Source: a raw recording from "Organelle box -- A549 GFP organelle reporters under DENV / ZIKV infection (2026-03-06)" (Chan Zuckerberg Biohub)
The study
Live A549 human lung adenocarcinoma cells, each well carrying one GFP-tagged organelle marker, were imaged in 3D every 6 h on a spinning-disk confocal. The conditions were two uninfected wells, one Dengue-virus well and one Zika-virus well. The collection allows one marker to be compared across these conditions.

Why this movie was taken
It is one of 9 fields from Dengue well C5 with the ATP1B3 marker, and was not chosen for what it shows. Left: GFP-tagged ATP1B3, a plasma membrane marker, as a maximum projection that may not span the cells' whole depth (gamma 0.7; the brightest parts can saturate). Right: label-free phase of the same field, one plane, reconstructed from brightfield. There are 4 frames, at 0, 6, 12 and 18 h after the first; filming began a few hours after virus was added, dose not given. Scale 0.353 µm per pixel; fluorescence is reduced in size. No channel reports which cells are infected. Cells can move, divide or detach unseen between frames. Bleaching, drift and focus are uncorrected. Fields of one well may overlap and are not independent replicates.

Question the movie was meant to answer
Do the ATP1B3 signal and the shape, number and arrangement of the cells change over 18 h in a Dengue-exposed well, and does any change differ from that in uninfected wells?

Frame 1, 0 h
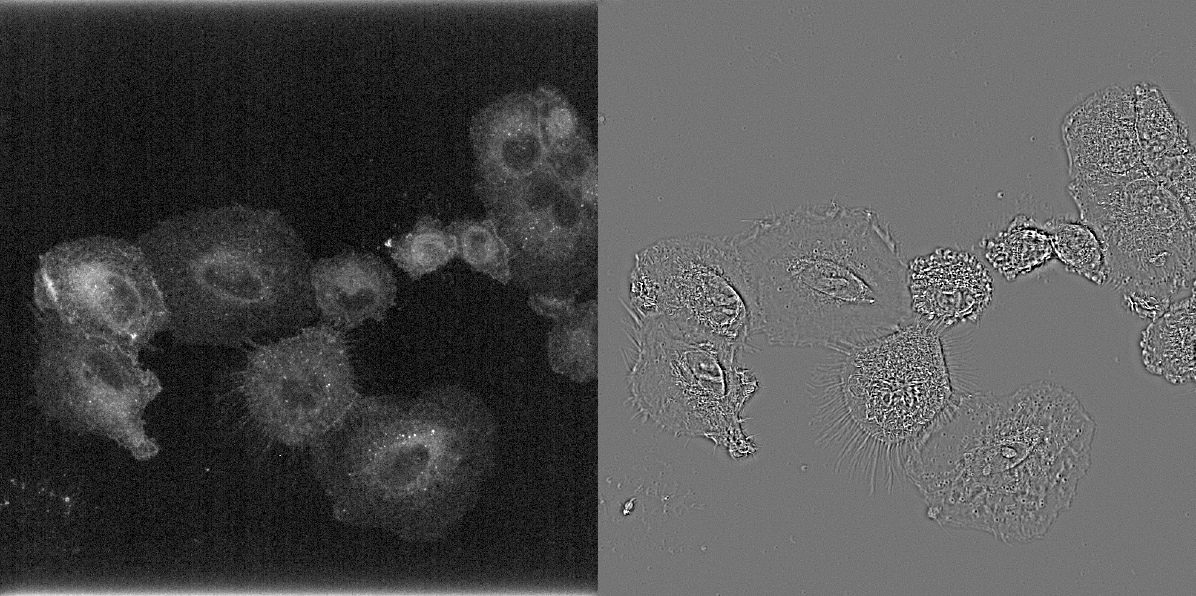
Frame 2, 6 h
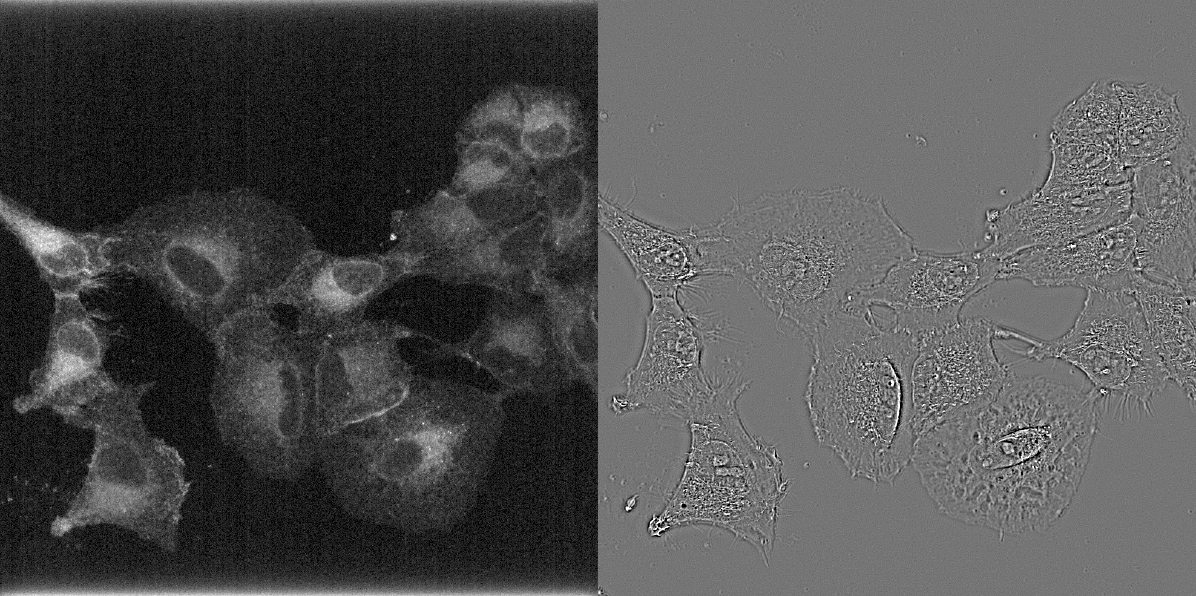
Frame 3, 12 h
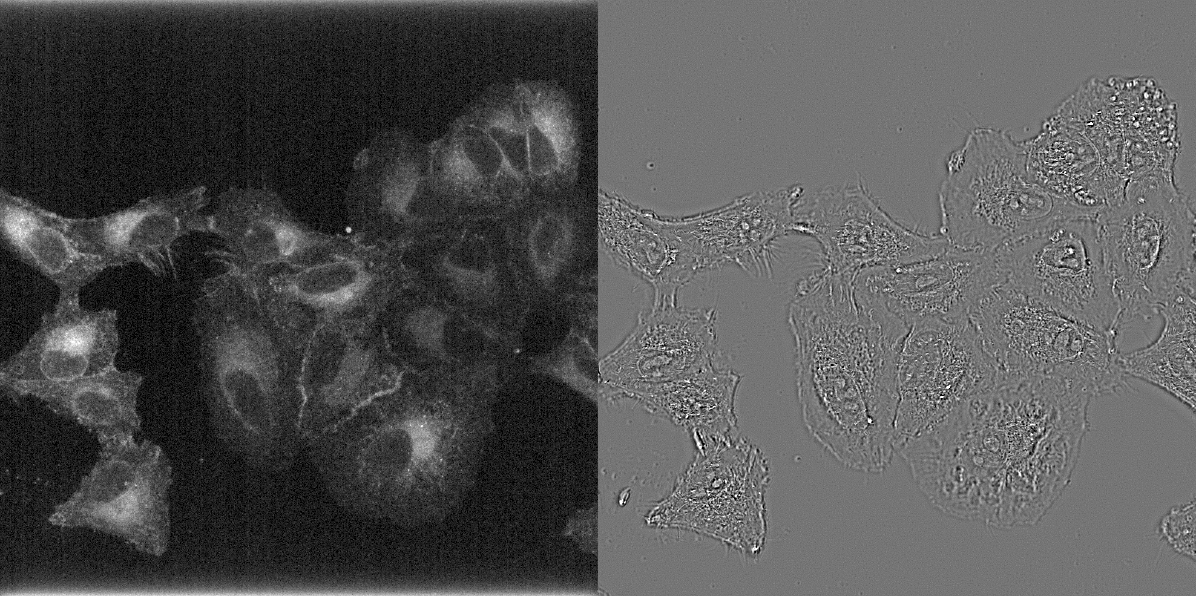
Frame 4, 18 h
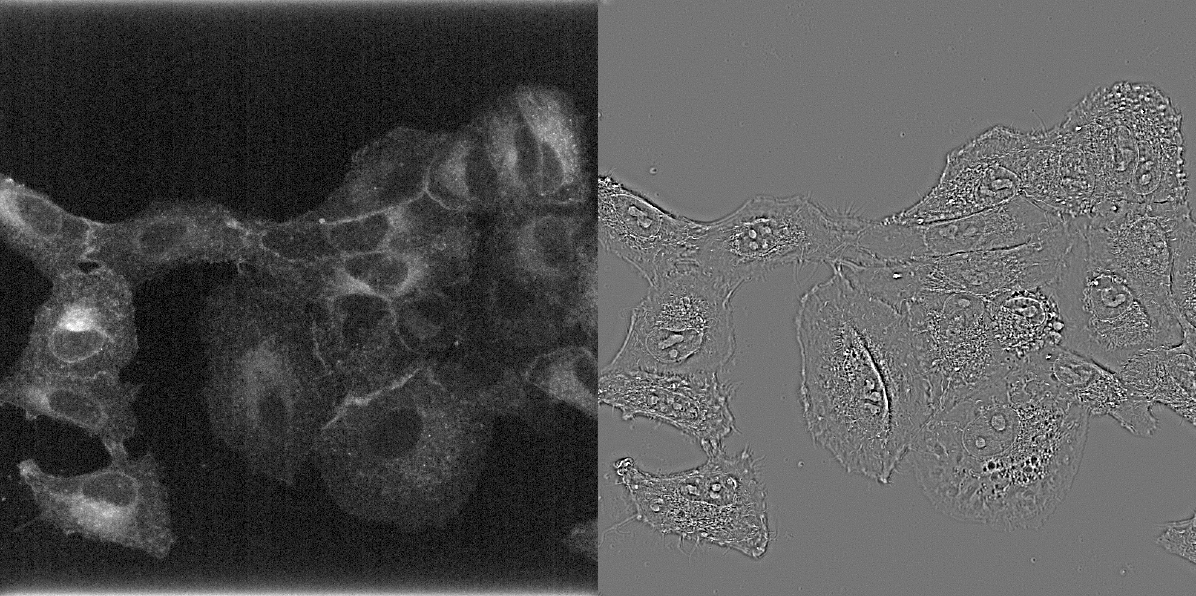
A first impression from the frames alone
Juxtanuclear ATP1B3 pool becomes a compact body against a flattened or indented nucleus. Between 6 and 18 h this cell's broad perinuclear ATP1B3 haze condenses into a bright cap, already strong at 12 h and sharpest at 18 h. The nucleus beneath it looks flattened or slightly indented on the facing side, and a clear ATP1B3 ring surrounds it. Other cells dim over the same interval, so a field-wide intensity change does not explain it. A dense structure that deforms the nucleus could be a compacted Golgi or recycling compartment around the centrosome. It could also be ER gathered at a Dengue replication site, which is known from other work to be perinuclear. Infection of this cell is a guess.

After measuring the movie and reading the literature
Tagged surface protein packs beside nuclei in virus-exposed wells
At 18 h, 27 of 81 bright internal patches of a tagged cell-surface protein were small and compact in three Dengue- or Zika-exposed fields, against 3 of 54 in three uninfected fields, which fits a known gathering of internal membranes by these viruses, though no marker showed which cells were infected.

What cannot be tested comes first: no channel marks infection, ER, Golgi or centrosome, no z-stack was available, and each virus has one well.

ATP1B3 is the beta-3 subunit of the sodium pump and belongs mainly at the cell surface. In these A549 cells the GFP fusion also shows a nuclear rim and a perinuclear haze, which I take to be an ER pool (inference).

In the flagged cell the haze is smaller and denser at 12-18 h than at 6 h: half-maximum area 116, 80, 77 um2, integrated excess level near 38-40. Its border with the nucleus becomes abrupt at 18 h by line profile, though an edge-gradient score did not agree. Neighbours dim by about 9%. The nucleus looks flattened; indentation is not shown. The pool changes side between 6 and 12 h, so the link between those frames is unproven.

Across three virus-exposed fields, 27 of 81 bright pools are compact at 18 h, against 3 of 54 in three uninfected fields; 0, 6 and 12 h do not separate. In shuffled crops, partly blind, sharp bodies are 11/27 against 0/27 (15/27 against 2/27 with unsure ones). Most come from DENV_8 (14/40) and ZIKV_2 (10/28). The main field alone is weak (3/13), and one uninfected field had 5/20 at 0 h. In phase, 11 of 11 sharp bodies are no rougher than their rim, and 14 of 14 uninfected hazes are rougher; the bodies were eye-chosen and smaller, so this is a lead. The flagged cell is borderline.

The best reading is the known flavivirus main replication compartment, ER gathered beside the nucleus: 50-300 um2, rising from 16 h after Zika infection in HeLa, and in Dengue. Dengue also raises perinuclear ER signal over 20 h. A Zika compartment disperses Golgi to its surface, which speaks against a plain compact Golgi. One paper saw DENV-2 spread evenly in Vero, which speaks against the lead. The first reader's ER guess fits better than its Golgi guess; neither is proven, and for the flagged cell ordinary thick ER remains a serious rival.

Maximum projection can turn thick or overlying ER into a bright cap and can fake hollows, but should do so in uninfected fields too. Display gamma was inverted before measuring.

What is left as new is small: a sodium-pump subunit as the marker, and the phase appearance. The decisive test is dsRNA or NS3, ER and Golgi stains in the same cells, with z-stacks and replicate wells.

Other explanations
1. Ordinary thick perinuclear ER/cytoplasm: about 0.3 for the flagged cell, 0.1 for the sharp bodies. For: uninfected2_0 has bright hazes and 5/20 compact pools at 0 h; target phase is borderline. Against: uninfected compact pools are 3/54 at 18 h, sharp 0/27.
2. Compacted Golgi or recycling compartment at the centrosome: about 0.1. For: position, and ATP1B3 is secretory cargo. Against: large homogeneous body; in Zika, Golgi is reported dispersed to the compartment's surface (PMC13517270). Needs markers; untested.
3. Inclusion of the GFP fusion or ER stress: about 0.05. Against: same reporter in uninfected wells gives 3/54. A virus-triggered form is untested.
4. Well, density or field effect: about 0.1-0.15. One well per virus, confluence not matched; two uninfected wells agree with each other.
5. Projection or imaging artefact: about 0.03 for the existence of bodies. Saturation is low and contrast fixed. Maximum projection can make thick or overlying ER look like a bright body, and can fake an indentation by overlap; it should do so in uninfected cells as well. It could account for the apparent hollows.

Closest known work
NEAREST, PMC10754076 (opened): live imaging of a luminal ER marker in Zika-infected HeLa cells; ER gathers into perinuclear main replication compartments of 50-300 um2 with dsRNA and NS proteins, rising from 16 hpi; DENV too. Same: place, size, compaction, broadly timing. Differs: HeLa, ER marker, infection markers; passages read do not mention ATP1B3 or phase. Left as new: only the marker and the phase appearance.
PMC9640912 (opened): DENV live imaging in U2OS; perinuclear ER signal rises over 20 h, not in mock. Differs: intensity rises, whereas the target's integrated signal is level.
PMC13517270 (opened): Zika compartment at the centrosome, usually toroidal, Golgi at its surface. Differs: fixed, other cells; I saw no clear toroids.
PMC5915449 (opened): Zika perinuclear factories from 12 h in Vero; DENV-2 evenly spread there, which is against a universal Dengue body.
Abstracts only: PMC7708840, PMC11915877, PMC10766649 (ER or cytoskeleton in flavivirus compartments); PMC7363852 (sodium-pump inhibitors and Zika; no localisation in the abstract).

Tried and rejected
First blob score caught membrane and cell edges; it did not separate conditions early (uninfected2_0 was highest at 0 h, 8.99 per 100k cell px) and in the main movie it fell from 12.02 at 12 h to 6.29 at 18 h, against a rising trend. It was replaced by shape- and size-limited pools; the 100 um2 cut was chosen after seeing the data. A 150 um2 cut keeps the 18 h difference (44/105 vs 7/54, includes other3). Edge-gradient sharpness did not separate conditions, and the target's own value was lower at 12 and 18 h (0.066, 0.077) than at 6 h (0.098), so the sharpening rests on the line profile and the eye. Solidity rejected for indentation. view_frames on other3 failed; identity unverified, so counts were redone without it. The published a check phase medians and p values include other3; the 11-of-11 count leaves it out.

